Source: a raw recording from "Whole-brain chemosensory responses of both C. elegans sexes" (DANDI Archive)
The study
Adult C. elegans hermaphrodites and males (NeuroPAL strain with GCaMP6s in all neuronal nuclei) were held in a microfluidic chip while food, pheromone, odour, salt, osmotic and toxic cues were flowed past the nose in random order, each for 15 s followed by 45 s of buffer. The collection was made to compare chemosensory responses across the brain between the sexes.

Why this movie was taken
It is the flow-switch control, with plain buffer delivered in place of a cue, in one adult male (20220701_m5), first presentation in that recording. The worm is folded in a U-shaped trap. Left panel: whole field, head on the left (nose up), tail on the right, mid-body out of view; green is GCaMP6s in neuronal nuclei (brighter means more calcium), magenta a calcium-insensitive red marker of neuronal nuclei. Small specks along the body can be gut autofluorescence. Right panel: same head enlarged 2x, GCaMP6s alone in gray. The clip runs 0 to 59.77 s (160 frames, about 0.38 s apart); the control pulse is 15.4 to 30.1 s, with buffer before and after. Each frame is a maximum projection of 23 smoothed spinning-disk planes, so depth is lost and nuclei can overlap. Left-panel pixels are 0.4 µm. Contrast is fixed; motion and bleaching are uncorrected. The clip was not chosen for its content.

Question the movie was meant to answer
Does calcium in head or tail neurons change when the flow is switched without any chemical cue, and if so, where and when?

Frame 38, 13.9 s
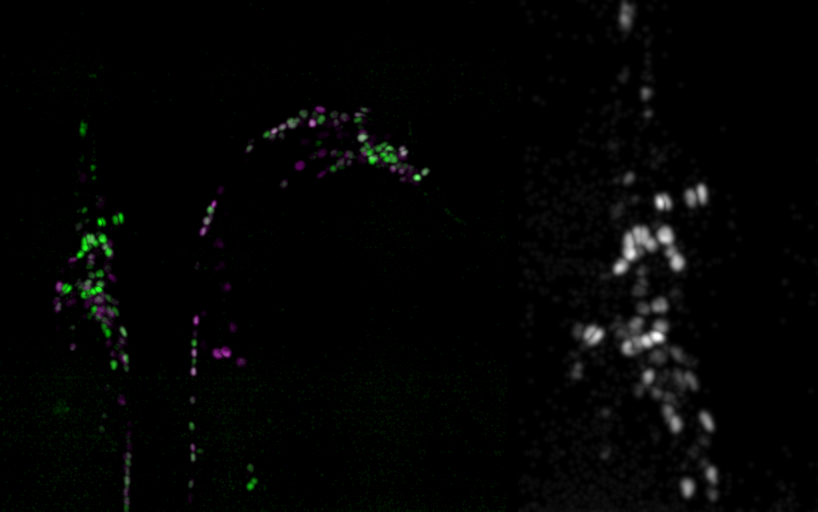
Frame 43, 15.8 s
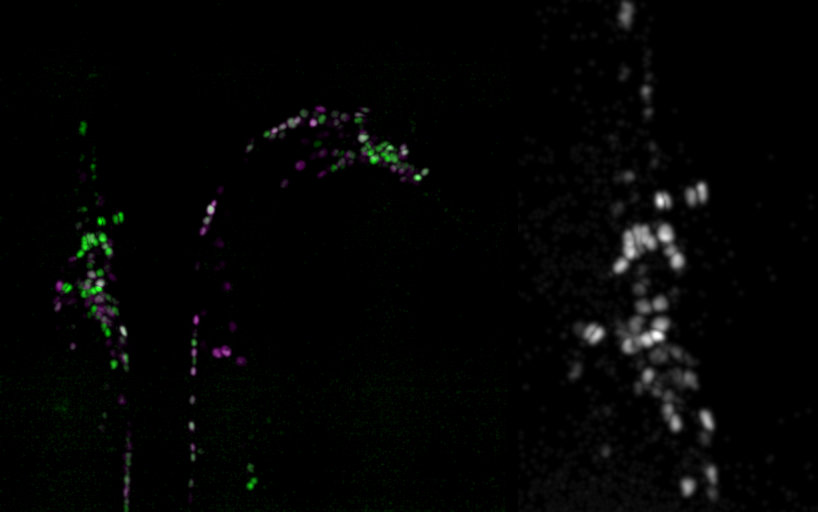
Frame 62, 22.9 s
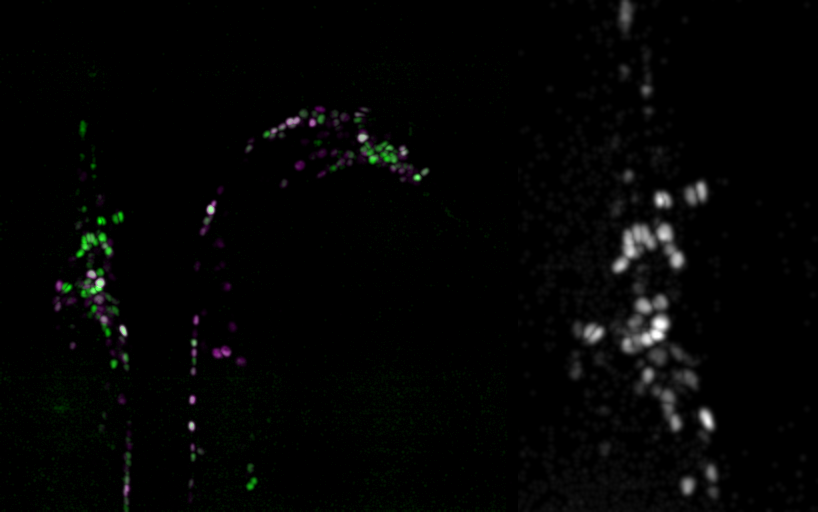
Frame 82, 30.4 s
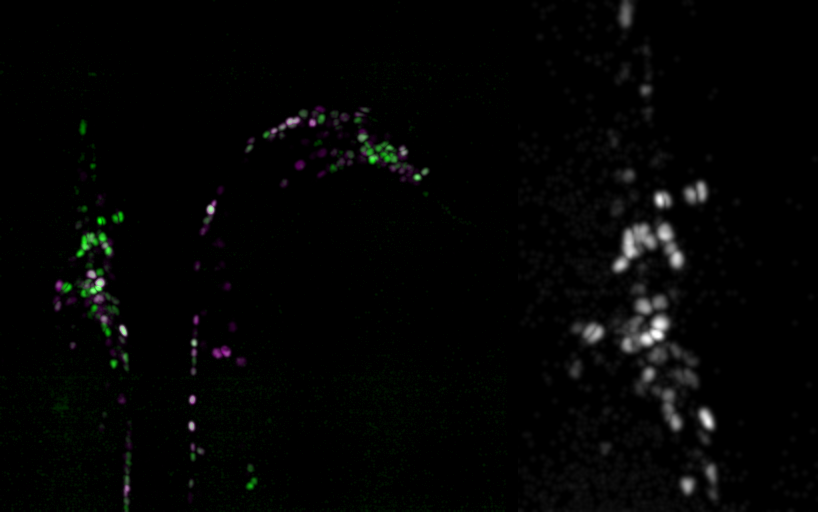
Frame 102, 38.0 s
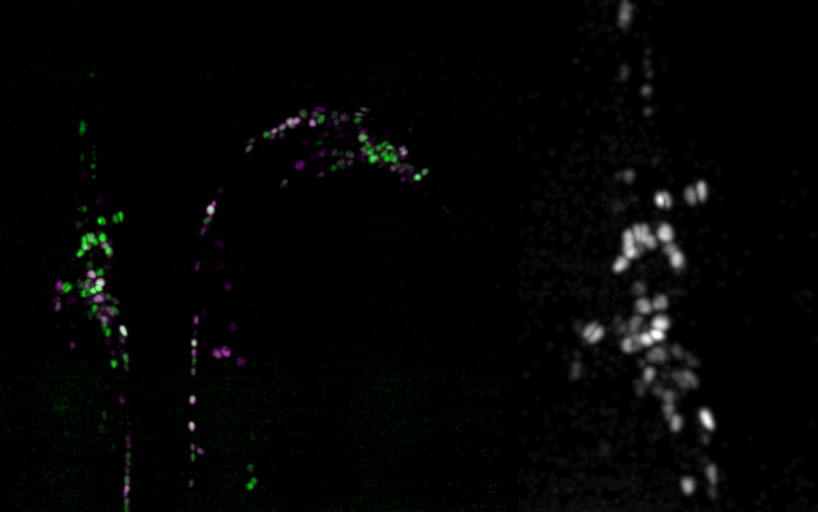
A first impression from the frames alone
An antiphase head neuron seems to lead both edges of the brain-wide state: it falls before the state starts and rises as it ends. Seen: this nucleus climbs to a peak near 9 s, falls before the raised group takes off at about 12.8 s, and is dim through the plateau (close-ups from 18.4 to 45.5 s). By 47.7 s it is bright again, while the end-of-row neuron is still near plateau and only clearly dimmer by 49 to 51 s. It then stays high to the end. A few other head and cord nuclei also begin to fall at 9 to 10 s, about 3 s before the rise. Established: forward and reversal command circuits inhibit each other. Inference: release from inhibition would put the fall of one set before the rise of the other, so this cell could help hold off or end the plateau. Slow extrusion of calcium in the raised cells could make them appear to lag at the end, so the lead at the start is stronger evidence.

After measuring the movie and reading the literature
Brain cells go quiet before their opponents activate
In trapped male worms, one set of neurons tended to go quiet one to four seconds before an opposing set switched on, but the first set did not return ahead of the second set's shutdown, so the neuron picked out at first leads only the beginning of the state.

Tests that failed or could not be run come first. The proposed lead at the end of the state fails at group level: antiphase neurons returned later than the raised neurons fell at 4 of 4 exits in three males. The chosen neuron itself is 0 to 1 s ahead at its single exit, unresolved. Causation, identity and behaviour cannot be tested here.

The lead at the start is real. The neuron climbs until about 9 s, falls, stays low through the plateau and jumps back near 47 s. Its fall begins at 9.2 s (8.9-9.5), while six raised cells begin at 13.3 to 14.9 s. Deconvolution keeps a gap of 3.4 to 4.9 s. Head motion begins at 12.4-12.8 s and the flow switch comes at 15.4 s, so neither explains it.

It is not a special cell. Fourteen of 15 antiphase cells with usable fits fell more than 1 s before the raised median, and 4 of 20 raised cells rose early as well. Across four males, antiphase falls preceded raised rises at 5 of 5 entries, by 1.1 to 3.9 s. Not every test agreed: hinge fits left two entries indistinguishable from zero, deconvolution with a 4 s decay left one, and 51 of 75 antiphase cells led by more than 1 s. Cells in one worm are not independent, so p values are nominal. The two hermaphrodite movies had no clear switch.

Across all nine edges the falling set moved first. That could be biology, the active set letting go before its opponent rises, or a property of the indicator. A linear simulation showed at most 0.1 s bias, but a cooperative dye response was not tested.

Processing matters. Maximum projection lets neighbours overlap, and the focal centroid shifts slightly as it dims. The bright cells used for visual comparison sit at or near the display ceiling and so look late to fall. The magenta channel, described as calcium-insensitive, carries the calcium signals and cannot serve as a control.

Roberts and colleagues predicted that forward neurons turn off before reversals and on before runs, and proposed calcium imaging as the test. If these antiphase cells are forward neurons, which is inferred, the entry half fits and the exit half does not. The source paper could not be read. Full 4981-volume recordings with NeuroPAL identities would settle this.

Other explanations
1. This cell gates both edges (about 5%). Needs a lead at both edges, uniqueness and perturbation. The first failed at exit (0 of 4 at group level; focal 0-1 s), the second failed (14 of 15 cells share the early fall), the third cannot be run.
2. Indicator nonlinearity makes every fall look earlier than every rise (about 20%). For: falls come first at 9 of 9 edges, so group identity and direction are confounded. Against: the linear simulation shows <=0.1 s bias and deconvolution keeps the order; a 4 s lead is large for it. Not tested: a supralinear (cooperative) dye response or slow calcium recruitment.
3. Unrelated slow declines that happen to precede each switch (about 15%). For: the step criterion also picks slow drifters (antiphase onsets at 4.7 and 5.0 s) and cells are not independent, so p values are nominal. Against: most antiphase onsets in m5 cluster at 8.5-10 s.
4. Display clipping or late-looking bright cells: likely explains much of the visual end lead; rejected for the start, where unclipped cells give the same answer.
5. Motion, focus or overlap (<5% for the start): motion begins ~3 s later, though part overlap of the focal nucleus is present.
6. Flow switch: excluded for the start, which precedes it.

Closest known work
PMC4798983 (Roberts 2016; passages read): nearest. It predicts that forward command neurons lead changes of direction: F-to-R almost always begins with the forward unit turning off, R-to-F with it turning on, and proposes calcium imaging as the test; it also shows AVA-AVB inhibition. Same: off-first at entry. Differs: sub-second pauses in crawling worms against 1-4 s here; its prediction for the exit is not met (0 of 4). Left as new: the entry order seen in 4 confined males and the failure at exit, both without identities.
PMC7338056 (Wang 2020; passages read): RIB falls in reversals and rises at their end; inhibiting RIB prolongs reversals. Differs: evoked reversals, identified cells, no early fall before reversal in the passages read.
PMC6624016 (Brennan & Proekt 2019; passages read): population activity predicts motor commands up to 30 s ahead; no off-first order in the passages read.
PMC13661047 (passages read): AVA and RME anticorrelated and long-lasting, citing Kato 2015; no edge lag seen in the passages read.
PMC8139836 (passages read): AIY decays at reversal onset, not stated to be seconds before.
PMC8570696, PMC11326294, PMC12768384: passages read; forward and reversal sets, not this lag. PMC10836760 could not be opened. Kato 2015 was not read and may show it.

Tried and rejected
Magenta as a motion reference: rejected. It carries the same calcium signals, with a larger fold change (m5 4.9x against 1.9x; larger in 11 of 11 modulated cells here, 27/30, 20/31, 11/17, 2/2 and 5/10 in the other movies), and green follows it with slope ~0.05-0.08 plus a stable pedestal in 6 of 6 movies. In the movies with fewer steps (5/10, 11/17) the fold-change difference is weak. Swapped colour labels are my inference; heavy crosstalk is the alternative. The two channels are therefore not independent evidence. Magenta tops out at 165/255 and was rescaled, with clipped spans excluded at exits. Comparing only the earliest antiphase cells was replaced by medians of all cells because it favours a lead. Wide green fits (ROIs 43, 36, 32) were not used.

